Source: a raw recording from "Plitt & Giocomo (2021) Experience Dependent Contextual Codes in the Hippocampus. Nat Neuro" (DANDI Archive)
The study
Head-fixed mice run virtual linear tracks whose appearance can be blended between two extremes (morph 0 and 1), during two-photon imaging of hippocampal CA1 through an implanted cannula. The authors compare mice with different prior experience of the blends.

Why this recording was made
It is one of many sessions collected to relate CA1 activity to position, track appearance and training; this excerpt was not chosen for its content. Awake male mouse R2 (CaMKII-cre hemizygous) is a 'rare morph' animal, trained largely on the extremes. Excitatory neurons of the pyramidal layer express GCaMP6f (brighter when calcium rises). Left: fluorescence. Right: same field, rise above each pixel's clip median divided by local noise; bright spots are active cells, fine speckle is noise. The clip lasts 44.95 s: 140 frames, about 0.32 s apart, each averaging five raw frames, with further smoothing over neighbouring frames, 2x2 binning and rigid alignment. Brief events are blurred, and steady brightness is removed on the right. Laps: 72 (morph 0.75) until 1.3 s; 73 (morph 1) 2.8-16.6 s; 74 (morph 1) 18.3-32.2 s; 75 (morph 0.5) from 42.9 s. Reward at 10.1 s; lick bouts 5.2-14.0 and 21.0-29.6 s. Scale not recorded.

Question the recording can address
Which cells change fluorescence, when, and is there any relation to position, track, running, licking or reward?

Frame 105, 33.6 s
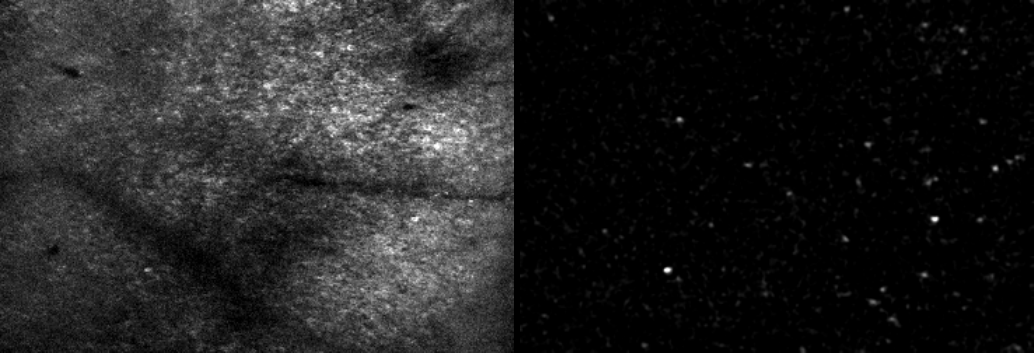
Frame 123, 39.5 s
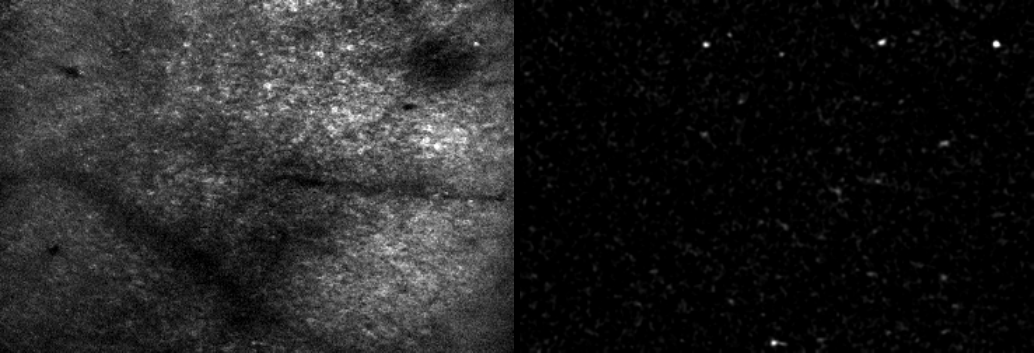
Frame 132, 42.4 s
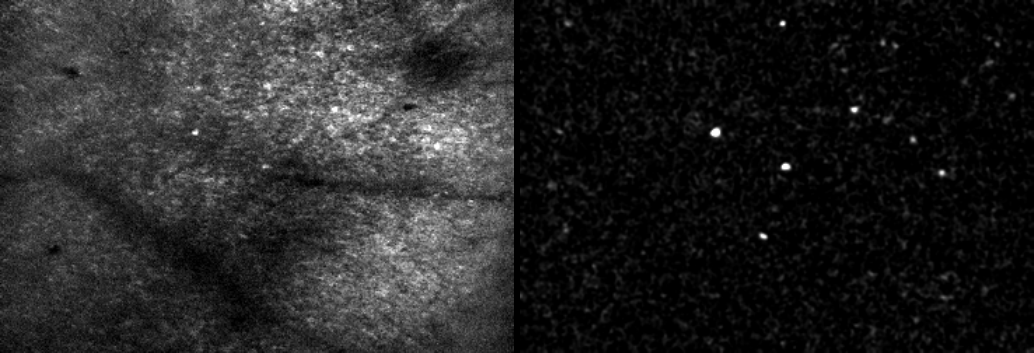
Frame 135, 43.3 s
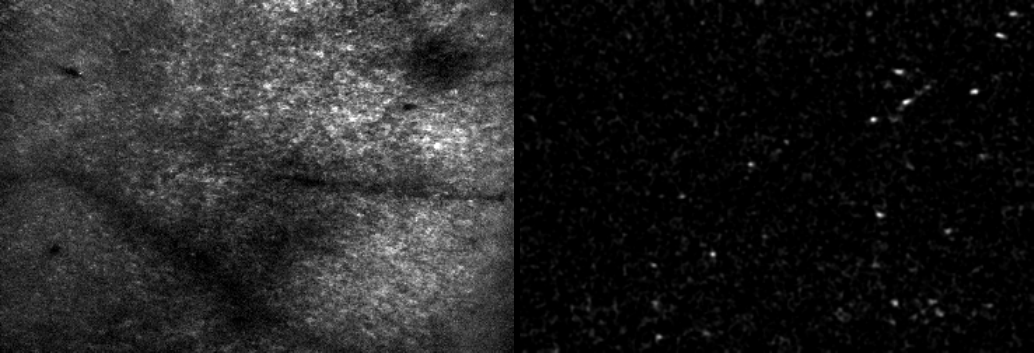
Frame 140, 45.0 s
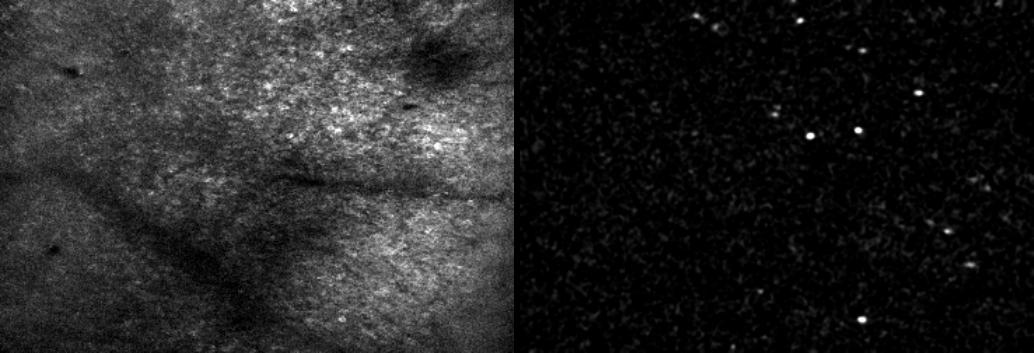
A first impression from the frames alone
Some cells fire again and again, seconds apart, during steady running with no track. Seen: the top cell peaks near 36.2, 38.8 and 40.7 s, the left-of-centre cell is active at 34.6, about 37 and 42.4 s, and the lower-right cell at 34.6-37.5 s and again at 40.7-41.1 s, each at an unchanged soma position. Speed stays near 60-77 cm/s, so replay at rest does not fit. Inference: the cells may carry repeating distance or time signals, perhaps inherited from periodic entorhinal inputs, or may respond to tactile or odour cues on the running surface that return with each turn. Intervals differ (about 2.6 and 1.9 s for the top cell), so there is no strict period here.

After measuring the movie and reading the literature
Some memory-area cells fire repeatedly between laps
While a mouse ran fast for about ten seconds between two virtual laps, 7 of 68 active hippocampal spots lit up two or three separate times at irregular spacing after being quiet on the laps; there is no shared beat, the excess of repeats rests partly on the three cells first noticed, and it was not specific to long gaps in the two other mice that had one.

After lap 74 the mouse ran on for about ten seconds, some seven metres at 60-77 cm/s, before lap 75. The first reader saw three cells light up more than once there, and this is correct. On raw-panel fluorescence the top cell peaks at 36.2, 38.8, 40.7 and weakly at 42.4 s, the left-of-centre cell at 34.6, 36.9 and 42.4 s, and the lower-right cell at 34.9 s (a long event) and 40.7 s. Somata stay in place and the image is steady. On the two preceding laps none rises above 2.2 noise units.

What speaks against a wider claim comes first. In the two other mice with a long gap, repeats were not gap-specific: F5 had none of 24 active cells, and F2 had 19 of 167 but 18 of 142 on a lap. In the main movie 7 of 68 gap-active cells repeated against 2.8 expected, but without the three chosen cells the count is 4 against 2.1 (p=0.16), significant only at a lower threshold (16 against 5.7). No second long gap exists for this mouse, so recurrence was not tested.

The firmer result is which cells were active. Laps 73 and 74 share 20 active cells, more than chance (7.4), while the gap shares only 1 of its 68 with each lap, fewer than chance (6.8 and 5.9). The same signals show position tuning shared by the laps, so the method can find structure. Events per metre in the gap are about half those on laps. Ordinary remapping between two contexts would look like this.

The proposed mechanisms are not supported. Intervals run from 1.9 to 6.8 s with no shared distance period (p=0.77), and the population state does not return (p=0.82). Surface cues are unlikely because the cells ignored the same treadmill during the laps, though turn angle could not be tested. Replay at rest does not fit fast running. Smoothing and averaging would merge repeats, not make them; the short excerpt limits 'gap-only' to this clip.

Several fields, or one broad field entered in bursts, remain indistinguishable. That the gap is a time-out is inferred from 3 of 3 long gaps following unrewarded laps; screen content is unknown.

The source paper could not be read. The nearest paper opened shows CA1 activity in a grey between-lap zone (PMC12229899), and irregular multiple fields are known (PMC3137630). What is left as new is a small count from one gap, of modest interest.

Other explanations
1. Periodic distance or time code from grid inputs: about 0.05. For: fast running, no recorded track position. Against: no common period (p=0.77; coarse, 2-s mean speeds); population state does not recur in the gap (-0.042 against -0.035 shuffled, p=0.82). A private period per cell cannot be excluded with 2-4 events.
2. Treadmill texture or odour at each turn: about 0.03. For: the surface returns. Against: 7 of 7 repeaters stay below 3 noise units on two laps (about 9 m) of the same treadmill. Context-gated tactile responses and the turn angle are untested (circumference not recorded).
3. One broad between-lap field entered in bursts: about 0.3, contained in the best explanation and not separable from it. For: the top cell's first two troughs stay at 9 and 12 grey levels; the lower-right cell and cell (424,277) have long events. Against: the left-of-centre cell returns to baseline between events.
4. Excess repeats by chance or by selection of three striking cells: about 0.25. For: 0 of 2 other gaps gap-specific; p=0.16 without the three. Against: p<0.001 without them at a lower threshold.
5. Motion, focus or display artefact: under 0.05. Shift <=0.05 px; events visible in the raw left panel. Shared rises near 40.7 and 42.4 s could include a small common factor.
6. Replay at rest: under 0.02. Speed is 60-77 cm/s.
DATA PROCESSING: five-frame averaging and 1-2-1 smoothing merge close events, so they hide repeats rather than create them. Subtracting the clip median cannot make separate peaks. A single plane could mix a cell with out-of-focus neighbours; centroid agreement argues against it for the three cells only. The 45-s excerpt holds one long gap, so 'gap-only' means only in this excerpt.

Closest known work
Nearest opened: PMC12229899 (Sosa, Plitt & Giocomo 2025), same lab, head-fixed VR with a 450 cm track, CA1 two-photon imaging, grey 'teleport' zone with up to 10 s jitter between laps. Same: CA1 activity between laps (reward-relative sequences extend sparsely into the zone). Differs: the passages read do not treat repeated firing by one cell within a gap. Left as new: only a count, in one gap, of irregular repeats by cells quiet on the laps.
- PMC3137630 (Park 2011; opened): CA1 cells have multiple irregular fields in larger spaces and remap between enclosures. Same: irregular repeats. Differs: freely moving rats, electrodes.
- PMC5321734 (Geiller 2017; opened): deep CA1 cells with several landmark-tied fields on a treadmill. Differs: landmarks present.
- PMC10712950 (eLife 2023; opened): time and distance cells in treadmill running. Differs: one peak per run is analysed.
- PMC6397000 (Bourboulou 2019; opened): place coding is poorer without local VR cues. Differs: still a track.
- PMC7544510 (Fournier 2020; opened): distance run influences CA1 and V1 position codes.
- PMC4622933 (Villette 2015, recurring CA1 sequences): not open, known only from a reference entry; a lead, perhaps closer than all the above.

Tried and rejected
- Common spatial period, 90-255 cm: p=0.77.
- Population recurrence in the gap: none, p=0.82. Other recurrence shuffles in a check gave undefined values and are not used.
- Motion and focus: rejected.
- Property of long gaps in general: not supported, 0 of 2.
- Excess independent of the three named cells: p=0.16 at the main threshold, p<0.001 at the lower one; mixed.
- Higher overall activity: rejected; 10.5 events per m against 20.9 and 18.2 on laps.
- Fast-running windows: 0 repeaters in 2.8-6.5 and 14.5-21.5 s against 3 and 4 in 7-s gap windows; counts too small.
- Treadmill angle: not measurable.

